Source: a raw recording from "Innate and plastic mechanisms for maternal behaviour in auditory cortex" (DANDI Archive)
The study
The authors image calcium in excitatory or inhibitory neurons of the auditory cortex of female mice while playing pure tones, recorded pup distress calls and calls morphed in tempo. They compare pup-naive virgins with females that have experience of pups, and ask how much of the cortex's sensitivity to pup calls is innate and how experience and oxytocin shape it.

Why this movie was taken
It is one of many recordings in the collection and was not chosen for what it shows, so it may be uneventful. Mouse EV27 (C57BL/6) is a virgin female co-housed with a mother and litter. Left auditory cortex, in vivo, two-photon; one grey panel. A calcium indicator (listed as unknown) reports excitatory neurons: a cell brightens as calcium rises with firing. Prototypical calls, with the most common interval between syllables, were played; the session name lists 71b, j4a and 61f. Sound times are not stored, so no change can be tied to a call. The clip covers 0 to 59.14 s (232 frames, about 0.26 s apart), from raw frames 503-736 of 1220. Each frame is a running mean of 3 frames (0.8 s), lightly smoothed, with fixed contrast, gamma 0.7 and 1.5-fold enlargement. Motion and bleaching are uncorrected. Scale is not recorded; the picture may be rotated or mirrored.

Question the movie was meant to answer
Do excitatory neurons in the auditory cortex of a pup-experienced female change in calcium during a session of prototypical pup calls, and if so, which ones and when?

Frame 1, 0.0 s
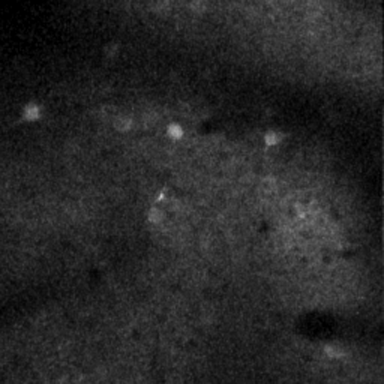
In this patch of auditory cortex, excitatory neurons receive sound-driven input from the thalamus and from one another, under the control of inhibitory neurons that are not labelled here. When such a cell fires, voltage-gated channels admit calcium, the indicator binds it and the soma brightens; pumps then clear the calcium, typically over about a second. In other work, auditory cortex responds sparsely to sound, and experience with pups, helped by oxytocin, shifts the balance of excitation and inhibition so that pup calls drive cells more reliably. The recording asks which cells in this co-housed virgin change calcium during a session of prototypical calls.

At the start most of the tissue is quiet or only weakly labelled. Three compact somata stand out, two with short stubs of process, while a few others are faint, some ring-like as expected when the indicator stays out of the nucleus. The filled bright somata could be active, but heavy expression or a stressed cell would look the same in one frame. A small, intense spot beside a dim soma is probably a process or debris. Diffuse haze comes from neuropil, the mesh of dendrites and axons, and the dark bands and holes are probably blood vessels or their shadows.

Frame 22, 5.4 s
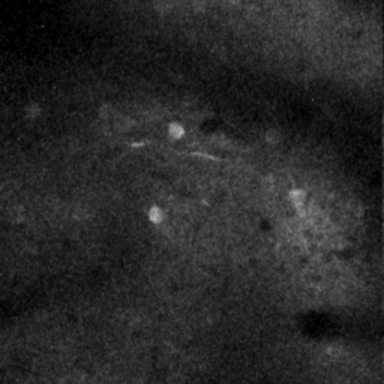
One excitatory neuron fired, probably a burst, and a second followed near the end. The dim soma below the middle bright one brightened steeply by 1.0 s, briefly with the thin dendrites leaving its base, suggesting that spikes invaded the dendrites and opened calcium channels there. The dendrites faded within the next second. The soma's own decline paused between about 2.6 and 4.4 s, perhaps because more spikes topped up its calcium, and continued to 5.4 s; thin processes have more membrane per volume and clear calcium faster. The intense spot beside it also vanished by 1.8 s, so it was an active process rather than debris; whether it belongs to this cell is unclear.

The two outer bright somata faded steadily, so the first frame probably caught them after earlier firing. The soma between them dimmed only by about a quarter, which fits heavy labelling or slow clearance of an earlier load.

By 4.6 s thin processes lit up beneath that middle soma, probably dendrites of a neuron outside the plane, though a slight focus shift could contribute. Over the same second a compact soma at the edge of the bright neuropil rose steeply, reaching a peak by 5.4 s, so it has probably fired too. Activity is sparse and staggered.

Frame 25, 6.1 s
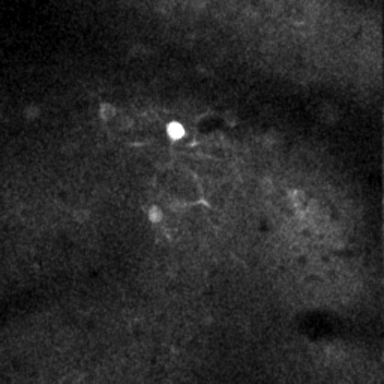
The middle bright soma has probably fired a strong burst. It brightens at each step from 5.4 s and exceeds the display range by 6.1 s; the 0.8 s averaging spreads the onset, so the real calcium rise may be faster. This makes a stressed, calcium-loaded cell less likely: its earlier moderate glow left ample room for calcium to rise.

A short process emerges from its base while a forked process beside it and a long, branching one below light up. Some may be this neuron's dendrites, carrying calcium from backpropagating spikes, but their connections are not resolved. The two processes lit earlier fade meanwhile, and the neuron that fired near the start keeps dimming.

A ring-shaped neuron nearby also becomes distinct, as do thin processes under the declining soma. So many structures sharpening together suggests a small focus shift, perhaps from brain movement, so the fainter changes are not secure evidence of firing.

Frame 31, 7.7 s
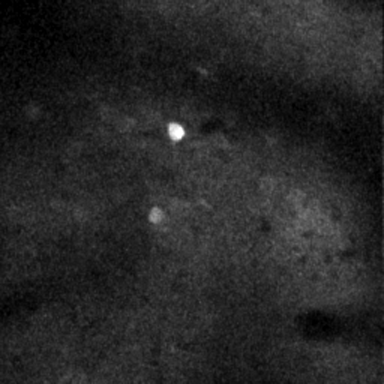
The burst in the bright neuron is over or waning, and its calcium is now being cleared. Its soma stays above the display range until about 6.9 s, then dims enough by 7.4 to 7.7 s for uneven brightness to show inside it, so the true peak is hidden. The process at its base and the thin branches below fade within about a second, leaving only a trace of the forked one. This repeats the order seen in the first neuron, as expected if thin dendrites clear calcium faster than the soma, though their link to this cell is still unproven.

Focus probably contributes. The dark hole beside the soma, likely a vessel without indicator, also loses its sharp outline, which calcium cannot explain. The ring-shaped neuron fades over the same interval, so it may simply have left the plane. A short process near the dark band becomes clearer from 6.4 s, either locally active or newly in focus. The earlier-firing soma dims only slightly, and no new soma clearly fires.

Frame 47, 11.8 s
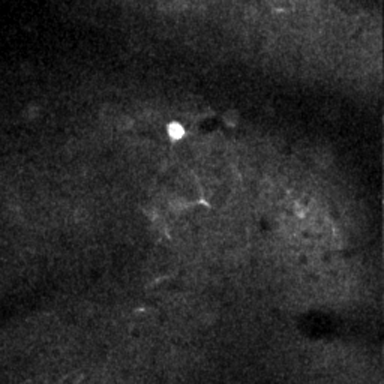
The bright neuron has probably fired a second burst after several seconds of recovery. Its soma dims steadily from 7.7 to 11.0 s as calcium is cleared, then jumps back above the display range by 11.8 s, with the process at its base reappearing. The first neuron fades almost into the neuropil by 11.0 s. Both somata therefore recover over many seconds, slower than the one second I first gave, which suggests a large calcium load, a slow indicator or some continued spiking.

The second rise is less solitary. The forked process between the two somata lights strongly, as do thin processes near the faded soma, a patch in the bright neuropil and a ring-shaped neuron across the vessel. Shared input could recruit them together, as a sound might, but the vessel also sharpens as it did at 6.1 s, so recurring brain movement may bring them into focus. Focus alone less easily explains the soma's large jump, though it could contribute.

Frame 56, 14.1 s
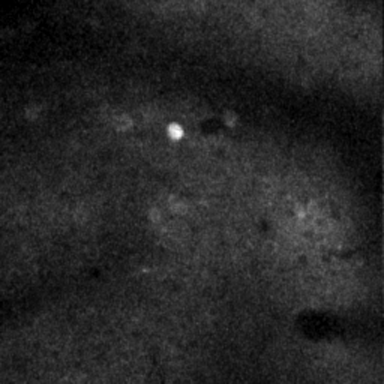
The bright neuron's second burst is ending and its calcium is being cleared again. Its soma stays above the display range until about 13.3 s, then dims enough by 14.1 s for uneven brightness to show inside it, while the process at its base disappears. The forked process fades over roughly 1.5 s and the other thin processes go sooner, the same order as after the first burst.

As it fades, the forked process appears continuous with a dim, soma-like patch at one end. It may therefore be that cell's dendrite rather than the bright neuron's, though overlap in depth could mimic a connection.

The ring-shaped neuron across the vessel brightens until about 12.5 s and then declines, which fits a modest calcium transient. By 14.1 s faint ring-shaped somata are clearer beside the bright neuron and near the former fork. Somata emerging as processes vanish suggests the plane shifted slightly, weakening the case that shared input recruited everything at 11.8 s.

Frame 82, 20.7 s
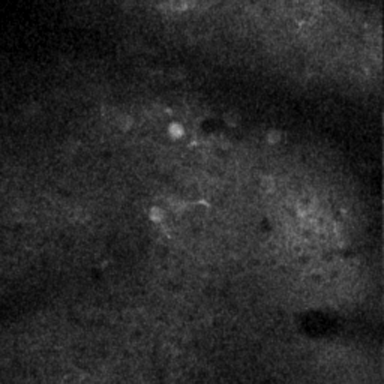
The first neuron to fire has probably fired again while the bright one recovers. The ring-shaped soma near the fork lies where that first neuron lit up near 1 s and has the same size, so it is almost certainly the same cell. It almost vanishes by about 16.9 s, creeps up from 17.4 s, then brightens steeply to a peak near 19.5 s, with a short process at its top. Calcium probably rose through several rounds of spikes. By 20.7 s it has lost nearly half of that signal and a different process shows at its base; the swap of processes suggests the plane also moved.

The bright neuron dims slowly throughout, with no third burst, so its calcium is still being cleared more than six seconds after its last strong signal. The fork relights by 20.7 s, again joined to the soma-like patch, while this neuron stays dim. That strengthens the earlier guess that the fork belongs to another cell.

The outer soma beside the dark band, bright at the start and since faded, also returns between 18.7 and 19.7 s with a smooth decline after it, which fits a transient of its own. A separate thin process in the lower tissue lights near 18.4 s. Activity is still staggered, with focus a lesser contributor.

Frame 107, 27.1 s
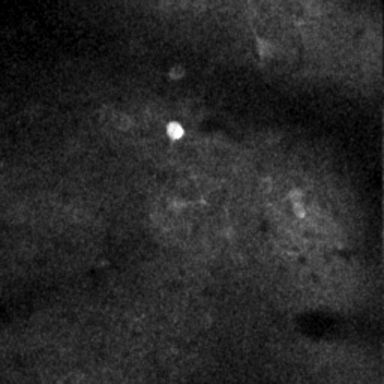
The bright neuron has probably fired at least two more bursts, now closer together. Its soma is near its dimmest at 22.3 to 22.8 s, rises steeply from 23.0 s to a peak near 23.8 s, partly recovers by 26.4 s, then rises above the display range by 27.1 s with its basal process visible again. New calcium therefore entered before the last load was cleared. The vessel is not sharper at 27.1 s, unlike at the earlier bursts, so focus is a poorer explanation for this rise.

As the first of these bursts begins, the long process beneath the soma lights again where it did near 4.6 s, and fades within about a second; it is an intermittently active dendrite or axon, whose owner is unresolved. The fork peaks around 24.8 s and is nearly gone when this soma peaks again, further evidence that it belongs to another cell.

Other neurons light in turn: a soma in the dark band by 21.8 s, with a side process, then slowly fading; an oval soma in the bright neuropil by 21.8 s, joined near 26 s by the neighbour that fired near 5 s; and a triangular, probably pyramidal, soma with a tapering process by 27.1 s. Activity thus looks staggered rather than shared. The first neuron near the fork fades to baseline by about 22 s, as its calcium is cleared.

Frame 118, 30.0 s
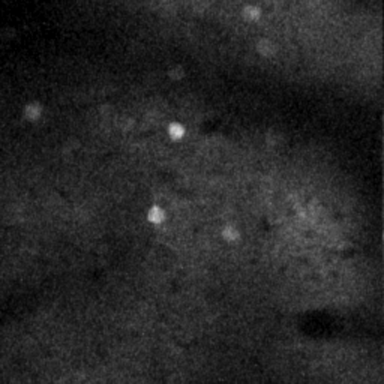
Several neurons fire within about a second of each other, a tighter cluster than before, followed by the first neuron. By 27.6 s a previously faint soma between the fork and the bright neuropil lights up with a long dendrite, and by 28.2 s thin processes radiate from it too. This is the clearest view yet of calcium rising in both soma and attached dendrites, as back-propagating spikes would produce. The dendrites are gone by 29.4 s while the soma is still fading. In other work, layer 5 pyramidal cells likewise show slower rises and decays in the soma than in dendrites [PMC6974354].

The outer soma near the tissue edge, one of those bright at the start, brightens again with a side process by 28.2 s, and another soma beyond the dark band peaks near 28.7 s. Both then decay smoothly, as real transients do. Shared input could recruit all three, though chance remains possible.

The bright neuron dims after its burst, still clearing calcium. From 29.4 s the neuron beside the former fork, the one that fired near 1 and 19.5 s, brightens about threefold by 30.0 s, so it has probably fired again; nearby vessel shadows barely change, so focus is a weaker explanation.

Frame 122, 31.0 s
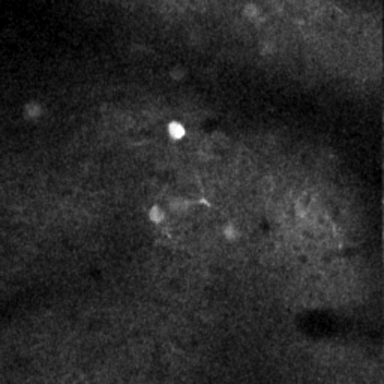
The bright neuron has probably fired again, before its previous calcium load was cleared: its soma brightens from 30.2 s and exceeds the display range by 31.0 s. The fork and its soma-like patch relight from 30.5 s, with a tapering stretch joining them. This strengthens the idea of one neuron whose dendrite branches there, although overlap in depth is still possible. The two cells rise together, unlike at 27.1 s, so shared input could be driving both, but it need not do so every time.

The first neuron, beside the fork, reaches its peak near 30.2 s and loses about a third of its signal by 31.0 s, becoming narrower while a fine process shows at its base. It falls faster than the bright neuron but about as fast as other cells here, so its rise is secure as firing and most of the decline is probably calcium clearance.

Fine processes in the bright neuropil and a faint ring near the vessel emerge as well. Fine structure is slightly sharper than a second earlier, so a small focus shift could reveal these and exaggerate the fork's return.

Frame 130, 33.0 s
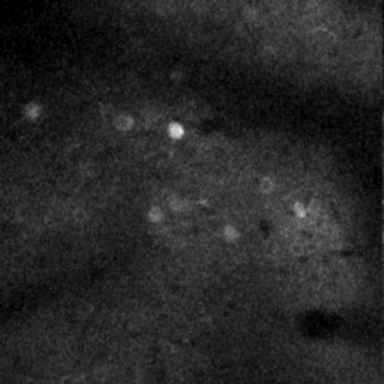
The bright neuron is clearing calcium again while firing probably passes to others. Its soma falls from above the display range to just below it by 33.0 s, with no new burst. The fork fades over about two seconds, but the soma-like patch joined to it stays visible, as expected if this is one neuron whose dendrite clears calcium faster than its soma.

The oval soma in the bright neuropil, probably the one active near 21.8 s, brightens from 31.7 s, peaks around 32.3 s and starts to dim. A ring-shaped soma beside the bright neuron emerges between 32.0 and 32.3 s and peaks near 32.8 s, which fits a modest calcium rise. The outer soma near the tissue edge, still fading from its burst near 28 s, gains a smaller second rise by 33.0 s, probably from a few more spikes. Staggered activity therefore continues.

The first neuron becomes round and ring-like again as its basal process disappears, suggesting the plane has shifted back slightly. Its brightness falls smoothly to about half over these two seconds, so this is mainly calcium clearance. The same shift could help reveal the new rings, including the one near the vessel.

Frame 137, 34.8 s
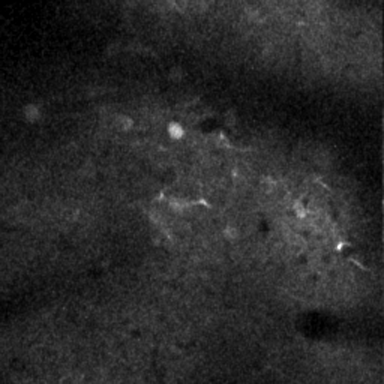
Many thin processes light up together while no soma clearly fires, so this is probably dendritic or axonal calcium combined with a shift of the imaging plane. The fork rises from 34.3 s, and the site of the intense spot seen at the start lights again at its other end by 34.8 s. A small spot at the far edge of the bright neuropil becomes intense between 34.3 and 34.8 s, and a branched process appears beside the vessel near the bright neuron. Shared input could drive them. Both intense spots rise well above their usual level, so they are the likeliest to be active.

The plane has probably moved as well: fine structure blurs by 33.8 s, then dark holes sharpen as processes replace the ring near the vessel, which may have left focus. The first neuron fades smoothly through both the blur and the sharpening, so its loss is mainly calcium clearance.

The bright neuron keeps slowly clearing calcium as the fork returns, so the two are again independent. The oval soma dims and partly reappears with the sharper focus, so I would not call that a second burst.

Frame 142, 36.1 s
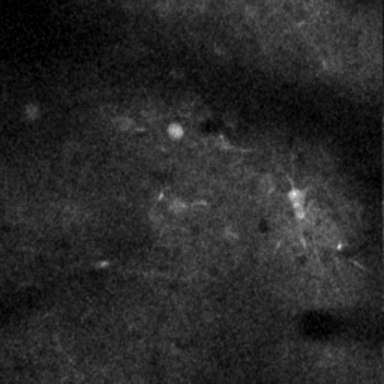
The neighbour of the oval soma, which also lit near 5 and 26 s, has probably fired its strongest burst so far. Its soma emerges at 35.3 s and brightens at each step to 36.1 s, while a tapering process grows distinct at its top and fine processes appear below the pair by 35.8 s. Soma and processes rising together fit spikes invading the dendrites, although the lower branches could belong to either cell. The oval soma brightens less, so it may be weakly co-active or partly overlapped by its neighbour.

The branched process beside the vessel near the bright neuron peaks at 35.3 s and widens into a soma-like body at its root, then fades by about half within a second. It is therefore probably part of a neuron that fired, not a stray process.

The fork's two ends clear at different times: one is already fading when the other, the site of the spot seen at the start, peaks near 35.3 s. Both are weak by 36.1 s while the soma-like patch persists, so the two ends may be separate processes. The intense spot dims only after about 35.6 s. In the lower tissue a site that lit near 18.4 and 25 s brightens again from 35.1 s, with a faint, long process, probably a recurrently active dendrite or axon. The bright neuron is still slowly clearing calcium.

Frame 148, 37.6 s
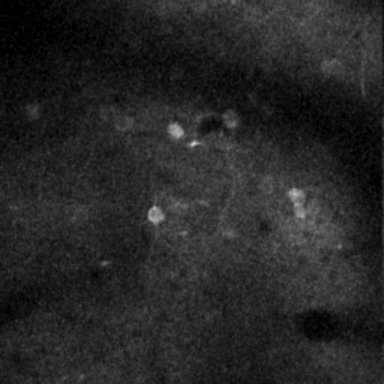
The first neuron has probably just fired again, while the pair in the bright neuropil clears its calcium. The ring-shaped soma beside the fork's soma-like patch, the cell active near 1, 19.5 and 30 s, is barely outlined at 37.1 s, then brightens steeply through 37.6 s, with fine processes at its base and side. Its dark centre fits indicator kept out of the nucleus.

The ring across the vessel, last strong near 12.5 s, about doubles between 37.1 and 37.6 s, so it has probably fired too. A long thin process appears at the same time. Fine structure elsewhere is no sharper at 37.6 s than at 36.9 s, so a plane shift is a weak explanation for the two somata, and shared input could have recruited them.

The pair's tapering process and lower branches vanish by about 36.9 s while both somata dim slowly, again the dendrite-first order, though blur at 36.9 s contributes.

A short process beneath the bright neuron lights from 37.1 s although that soma does not brighten. A process at this place also lit near 6 and 21 s, the second time with the soma again almost unchanged. It may belong to another cell or carry local calcium.

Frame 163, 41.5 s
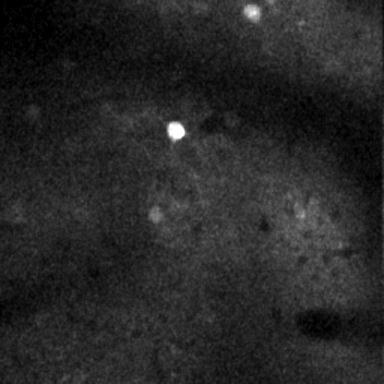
The bright neuron has probably fired two more bursts: its soma brightens by 38.4 s, partly recovers through 41.0 s, then jumps above the display range by 41.5 s. The vessel edge is softer at 41.5 s, so sharper focus does not easily explain the second jump. The short process that lit at 37.1 s fades as this soma first brightens, and the basal stub reappears at 41.5 s in a different place. That process is therefore probably another cell's.

Beyond the dark band, the soma that peaked near 28.7 s fires again and more strongly: it is bright by 39.4 s, peaks near 40.2 s with a faint process, then dims, probably clearing calcium after its burst. A different soma at the tissue edge, below the outer one active near 28 s, brightens with a side process to a peak near 39.2 s and has lost over half of that by 41.0 s, so it has probably fired too.

The first neuron, near the fork, stays near its peak until about 38.4 s and then fades, as do the neuropil pair and the ring across the vessel, fitting calcium clearance without new bursts. Firing remains staggered.

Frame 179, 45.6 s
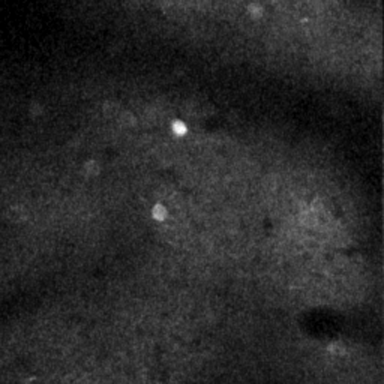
Two more cells have probably fired about together while the bright one clears its latest calcium load. The first neuron, near the fork and faint until 42.8 s, brightens by 43.5 s and steps up to a peak near 44.8 s, at least the fifth rise in this cell since about 1 s. A short process shows at its top and later at its base. By 43.5 s a cell beside the large dark oval, probably a vessel, also lights strongly with fine branches; a soma at this site was bright at the start and faded over the first seven seconds, so it is probably the same neuron. Its branches are gone by 44.3 s while the brighter part fades until 45.6 s, again the dendrite-first order. Shared input is possible, but one coincidence cannot show it.

The bright neuron stays above the display range until about 44 s, then dims without a new burst. The neuron beyond the dark band fades steadily, fitting clearance, and the neuropil pair becomes indistinct. By 45.6 s the tissue has shifted sideways by about a fifth of a soma's width, so the faint ring newly visible near the first neuron may only have moved into focus.

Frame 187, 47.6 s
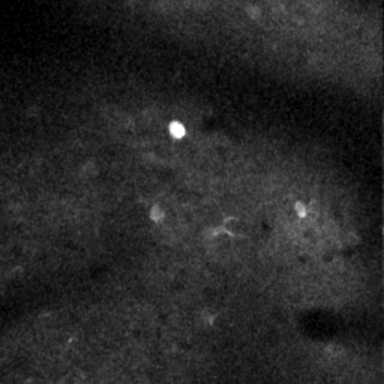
Two neurons have probably fired almost together, and a newly seen branched process has followed. The bright neuron's soma jumps above the display range between 45.8 and 46.3 s and stays there, with its basal process faintly visible by 46.6 s. Over the same step a soma in the bright neuropil, probably one of the earlier oval pair, emerges, then keeps brightening to about 47.6 s. Shared input could recruit both.

The branched process shows only traces at 46.3 s and fills in more slowly, until two arms join a hazy patch by 47.4 s. It resembles the fork but lies lower, next to the central soma that lit its long dendrite near 28 s, while the fork's own site stays dark. It may be another cell's dendrites or fine branches of that central neuron.

A small branched process in the lower tissue also appears by 47.4 s, while the first neuron re-brightens slightly near 46.9 s and then dims. The tissue is displaced sideways by about a fifth of a soma's width until 46.6 s and slides back by 47.6 s, so a plane shift probably contributes to the fainter changes. It less easily explains the bright neuron's abrupt jump, which came when the displacement was nearly constant.

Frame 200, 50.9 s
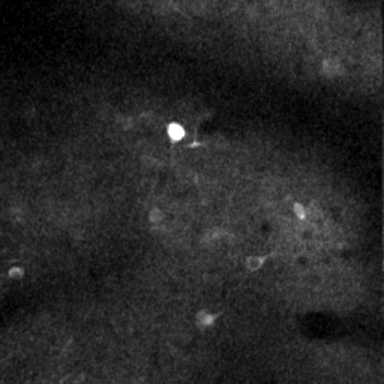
Three more neurons have probably fired together, and the bright one then fires again. Below the branched process, fine processes and a faint outline appear by 49.2 s, and a ring-shaped soma fills in by 49.9 s, its dark centre fitting indicator kept out of the nucleus. Over the same step the small branched process in the lower tissue gains a soma and brightens strongly. It is therefore probably part of an active neuron, not just a plane-shift effect. The first neuron also about doubles between 48.4 and 49.7 s. All three then dim. The sideways displacement has ended by now, so shared input is a fair possibility but unproven.

The bright neuron clears some calcium until about 50.2 s, then jumps by 50.9 s with its basal stub. A T-shaped process beside it, where one lit near 37.5 s, brightens first, by 50.4 s, which again suggests it belongs to another cell.

The upper arms of the branched process near the central soma fade from about 49 s while its hazy patch lingers, the dendrite-first order again. A soma at the tissue edge brightens from 48.4 s and holds. Another beyond the dark band rises from 50.4 s, probably with its own transient.

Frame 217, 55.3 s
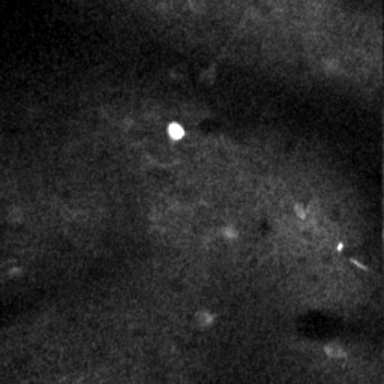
The soma between the fork and the bright neuropil, probably the cell that lit its long dendrite near 28 s, has fired again. It brightens from 51.7 s with that dendrite, strongest at 52.5 s; the dendrite is gone by 53.3 s while the soma fades slowly to 55.3 s. Repeating the dendrite-first order in the same cell makes rapid clearance from thin processes more convincing, though a plane shift could hasten the loss.

The true fork relights from 52.5 s, peaks near 53.0 s and fades by 54.8 s. One arm points up toward the bright neuron's base, so a link between them remains possible, although they have often been active separately. The bright neuron stays above the display range throughout, and its saturated area keeps growing until about 53.3 s, so it probably went on firing; that area shrinks by 55.3 s. The T-shaped process fades by 52.5 s regardless, further evidence that it belongs to another cell.

The ring-shaped soma fades by 53.3 s, while the oval and lower somata dim gradually. An intense spot at the far edge of the neuropil, apparently the site active near 34.8 s, returns from 54.5 s with a straight neighbouring process by 55.3 s, probably a recurrently active neurite. The neuron beside the large vessel that lit near 43.5 s rises again from 54.8 s, probably firing.

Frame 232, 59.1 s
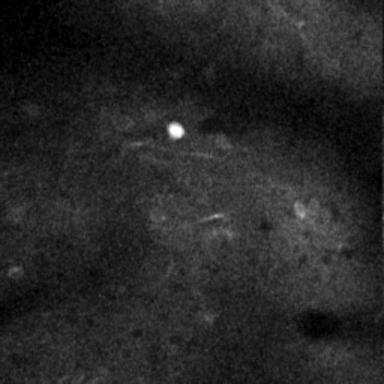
The neuron beside the vessel next to the bright one has probably fired again. Its soma and a thin side process, at the site of the branched process that lit near 35 s, appear together by 56.6 s and stay strong at 57.3 s. The process then fades, leaving only a faint soma by 59.1 s, the dendrite-first order again. The outer soma near the tissue edge, active at the start and near 28 s, also brightens briefly around 56.6 s, and the lower edge soma that lit near 49 s rises again by about 57.7 s. Shared input is possible for the first two.

The intense spot and its straight neighbour fade together by 57.3 s, which suggests they are parts of one neurite. The bright neuron's core stays above the display range to the end, but its saturated area shrinks, fastest after about 58 s, so its prolonged firing has probably eased.

By 59.1 s the oval soma brightens again, and thin processes light under the bright neuron, where they lit near 4.6 and 23.6 s, and near the fading central soma. The vessel edge is not sharper, so these are more likely local or dendritic calcium than a focus change, though their parent cells are unknown.

Overall, a few neurons fire sparsely, mostly staggered, and several do so repeatedly; without sound times, none can be called call-responsive.

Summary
Excitatory neurons here turn synaptic input into spikes. Spikes admit calcium, the indicator brightens, and pumps then clear the load. Over 59 s a few neurons did this sparsely and mostly at different times, but several did it more than once. One neuron fired repeatedly, rising at about 6.1, 11.8, 23.8, 27.4, 31.0, 38.4, 41.5, 46.3 and 50.9 s. It recovered over many seconds in between, then stayed high until near the end, probably through continued firing. The first neuron to fire, near the fork, lit at about 1 s and again near 19.5, 30.2, 38, 44.8 and 49.7 s. A central soma with a long dendrite fired around 28 and 52 s, and a neuron beyond the dark band near 28.7 and, more strongly, 40 s. An oval pair in the bright neuropil brightened intermittently. Dendrites usually faded before their somata. Small clusters near 28, 37.6, 43.5, 46 and 49.9 s could reflect shared input or chance. The tissue slid sideways between about 45 and 47.5 s and slight plane shifts occurred, so faint appearances are weaker evidence.

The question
The movie answers partly. Some excitatory neurons in this co-housed female clearly change calcium during the session. The repeatedly active neuron is the best case: moderate at 0.0 s, lower again after bursts at 14.1 and 33.0 s, and beyond the display range at 41.5 s. The first neuron, with at least six rises at one unchanged site, the neuron beyond the dark band, strong at 41.5 s but faint or absent at 33.0 and 59.1 s, and the central soma, fading at 33.0 s after firing near 28 s, are also convincing. Isolated fine processes are harder to assign to a cell. Without sound times, the movie cannot show whether calls caused any change, and one animal cannot show an effect of experience.

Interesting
1. The repeatedly active soma looks filled even when dim and unsaturated, whereas several others are ring-like, and it recovers slowly. Indicator may have entered its nucleus. In mouse somatosensory cortex, expression of GCaMP6m over many weeks, when nuclear filling was common, went with slower and wider transients but also with fewer and smaller ones [PMC9699699]. Its slow recovery fits that, but its frequent bursting does not. Confidence is low, since optical sectioning could hide the nucleus and the indicator is unknown. A depth stack and targeted electrical recording would test this.

2. That neuron rises twice in the first 20 s but about seven times afterwards. This could reflect arousal, changed input or growing excitability, or chance. Confidence is low. The full recording, with sound times and pupil or running measurements, would help.

3. Fine processes sometimes light without a clearly firing soma, as at 34.8 and 59.1 s, and several sites do so repeatedly. They could be local dendritic events, axons, or dendrites of cells outside the plane. In layer 5 of mouse visual cortex almost all tuft events accompanied somatic ones [PMC6974354], which favours cells outside the plane. Confidence in local events is low. Fast volumetric imaging of sparsely labelled cells with a calcium-insensitive second marker would separate these from focus shifts.

